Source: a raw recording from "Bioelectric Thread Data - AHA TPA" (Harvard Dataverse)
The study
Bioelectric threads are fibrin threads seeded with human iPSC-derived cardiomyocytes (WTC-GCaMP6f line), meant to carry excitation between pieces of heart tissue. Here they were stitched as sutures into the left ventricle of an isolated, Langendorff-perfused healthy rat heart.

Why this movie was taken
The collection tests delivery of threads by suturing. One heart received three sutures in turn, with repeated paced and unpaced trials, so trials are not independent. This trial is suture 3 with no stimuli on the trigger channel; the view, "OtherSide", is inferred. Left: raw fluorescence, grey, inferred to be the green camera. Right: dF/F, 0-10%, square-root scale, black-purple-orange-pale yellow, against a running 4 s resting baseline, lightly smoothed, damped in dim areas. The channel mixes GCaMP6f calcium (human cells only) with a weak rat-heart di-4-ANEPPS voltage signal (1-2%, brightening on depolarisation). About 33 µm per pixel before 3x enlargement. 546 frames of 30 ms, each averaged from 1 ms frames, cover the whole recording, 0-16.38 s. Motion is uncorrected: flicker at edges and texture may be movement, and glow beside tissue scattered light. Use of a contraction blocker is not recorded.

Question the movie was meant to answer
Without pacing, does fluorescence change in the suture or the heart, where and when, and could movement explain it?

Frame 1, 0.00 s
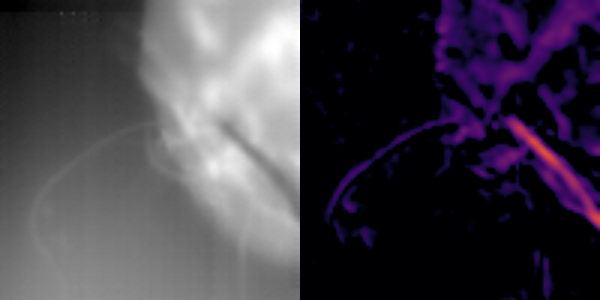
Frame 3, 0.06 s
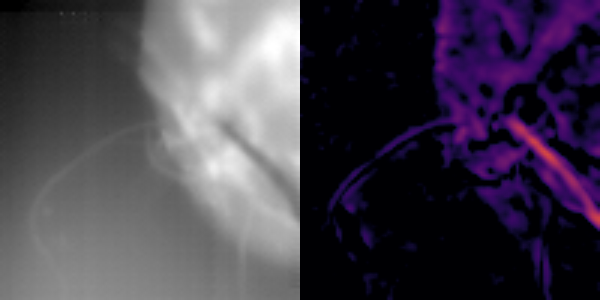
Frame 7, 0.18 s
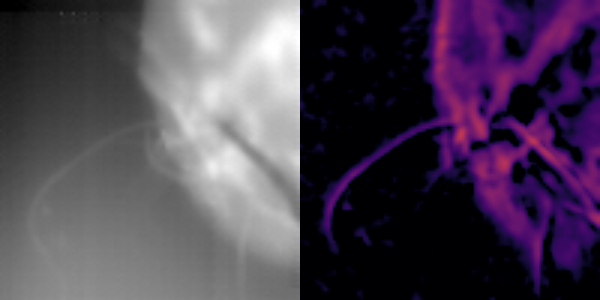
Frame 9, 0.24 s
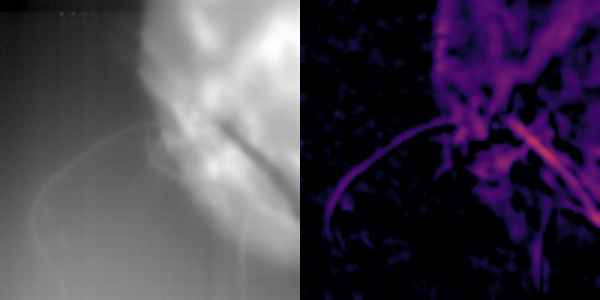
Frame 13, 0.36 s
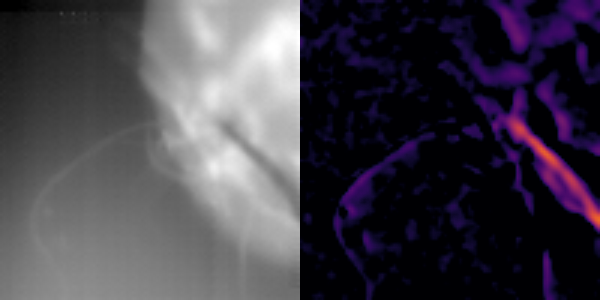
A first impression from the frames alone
The wall swing may need a second, independent driver besides the ventricular beat, possibly atria dissociated from the ventricle. Seen: even muscle fills recur about every 0.33 s. The swing starts near 0.30 s, slips from inner limit 0.12 s after a fill to just before one by 2.8 s, breaks into 0.2-0.24 s excursions near 5 and 6.3 s, and waxes and wanes (wide near 4, 9.5 and 13 s in the kymograph). Established: a linear pendulum driven steadily by one beat settles at the driver's frequency, so the notes' leading guess of rocking at a natural frequency does not easily give lasting phase slip. Inference: a slip of about half a cycle in 2.6 s predicts waxing and waning over several seconds, roughly as seen, if two periodic sources add. Atria beating faster than a ventricle in escape rhythm (AV block or dissociation) would fit both the slip and the slow 184/min ventricular rate. Pump pulsation or transient ring-down is equally open; no atrium is identified in view.

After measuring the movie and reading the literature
Heart sways out of step with its beat
In three of three recordings of one view of a single isolated rat heart, the heart swayed sideways by about 35-45 micrometres without keeping step with its regular beat, and faint repeating motions shared by six recordings suggest, but do not prove, that the apparatus rather than an independently beating atrium helps to shake it.

No pump log or atrial electrogram exists, so what drives the swing cannot be tested here; what is seen is that it does not follow the beat.

The first reader's observation holds. Registering the raw panel shows the visible heart moving sideways almost as one body by 1.0-1.3 px, about 34-43 um, with rod and tip in step and the free thread one frame late. After motion correction, a sharp brightening marks each ventricular beat at 0.326 +/- 0.008 s. Sideways motion is not locked to it in 3 of 3 movies of this view, while vertical motion is in 3 of 3. Simulated linear pendulums kicked only by these beats stay locked. The test is weaker in 029, which has a clear component at the beat rate. Averaging to 30 ms cannot make a 0.3 s swing, though it blurs beat timing.

So a linear pendulum driven by the beat alone is not enough. The proposed sum of two steady sources is not shown either: in main, power spreads over 2.5-3.4 Hz and one added tone explains 25%, less than random rocking usually allows.

Is there a sign of the apparatus? A small motion peak at 1.22-1.24 Hz appears in 6 of 6 movies, although ventricular rates differ and two trials are paced. Pooled over movies it is the strongest line between 0.8 and 2.2 Hz. Taken singly it is significant in only 3 of 6 sideways and 1 of 6 vertically, it was chosen after looking, and it equals the frame rate over 27; the thread top and fixed marks do not clearly share it. The heart also drops back about every 8 s in all six movies, yet only 2 of 6 drops preceded a larger swing. A pump and a bath-level or drip cycle are likely sources, by inference. Nonlinear driving by the beat remains open, since beat-locked kicks are present in 3 of 3.

The atrial reading is weak but not excluded. A 4.86-4.94 Hz component, a plausible atrial rate, is in 3 of 3 same-view movies and is not cleanly a harmonic of 1.235 Hz. It is no sharp line, however, and the ventricle beats faster than escape rhythm in rats with AV block, 113 +/- 37/min. I give it 5%.

Rocking resonance near 3-4 Hz is already reported in paced rabbit hearts and attributed to attachment (PMC7264405). What is left is one rat heart whose sway ignores its own beat: a caution for motion correction, not new biology.

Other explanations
A. Beat-driven rocking with nonlinear or strongly varying kicks, about 18%. For: phase-locked innovations 3 of 3. Against: simulations with equal or 50%-variable kicks stay locked (R2 0.44-0.93); nonlinear models were not run.
B. Atria dissociated from the ventricle contribute, about 5%. For: a group at 4.91, 4.86, 4.94 Hz (about 295/min) in 3 of 3 same-view movies, a plausible atrial rate; 4.86 misses 4 x 1.235 Hz by more than the resolution, so the harmonic account fails in 029; regular beats do not contradict complete block. Against: no significant sideways line there in any of 6 movies, frequency wanders (SD 0.09-0.19 Hz), no matching peak of note in other views; ventricle at 176-184/min exceeds rat escape after AV block (113 +/- 37/min). Edge-bound power does not discriminate, since an atrium out of view would also move edges.
C. Camera or table vibration, about 3%. The 1.23 Hz vertical motion is 0.019-0.022 px in heart but 0.001-0.006 px in the thread top, near its floor. The fixed top marks belong to the sensor image and cannot test vibration.
D. Registration, averaging or codec artefact, about 2% for the swing. Synthetic control passes. 1.2346 Hz equals the frame rate divided by 27, a coincidence that weakens the 1.23 Hz line; the fixed marks and thread top show no clear matching line.
E. Thread pulling the heart, below 1%: the thread lags. The remainder is unassigned.

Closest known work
Nearest: PMC7264405 (opened, keyword passages): freely hung Langendorff rabbit hearts show mechanical resonance at 3-4 Hz pacing, with large translation and rotation attributed to attachment and preparation in the bath. Same: rocking resonance near 3 Hz. Differs: rabbit, pacing-driven, peaks at the pacing rate or half of it. Left as new: only that the sway here is not locked to an unpaced beat, in one rat heart.
PMC6502940 (opened, passages): rats with complete AV block; atria 291-384/min, ventricles 65-123/min. Gives rates for the atrial rival; surgical block in vivo.
PMC10952556 (opened, keyword search only, no match) and PMC6224482 (opened, keyword search only, no match): motion in optical mapping.
PMC5003011 (not opened): fibrin sutures in rat heart, technology only.

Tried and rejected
One stable second tone: 25% in main, less than 11 of 12 AR(2)-noise surrogates. Atrial patch after motion correction: none seen, but not a discriminating test. Eight-second drops as sole kick: 2 of 6. 4.9 Hz as fourth harmonic of 1.235: fits 030 and roughly main, not 029. Background brightness as rig marker: inconclusive. Camera-shake test on top marks: not usable. Beats in 018, 024 and 020 were picked less cleanly (interval SD 0.007-0.029 s), so their lock values are rough.

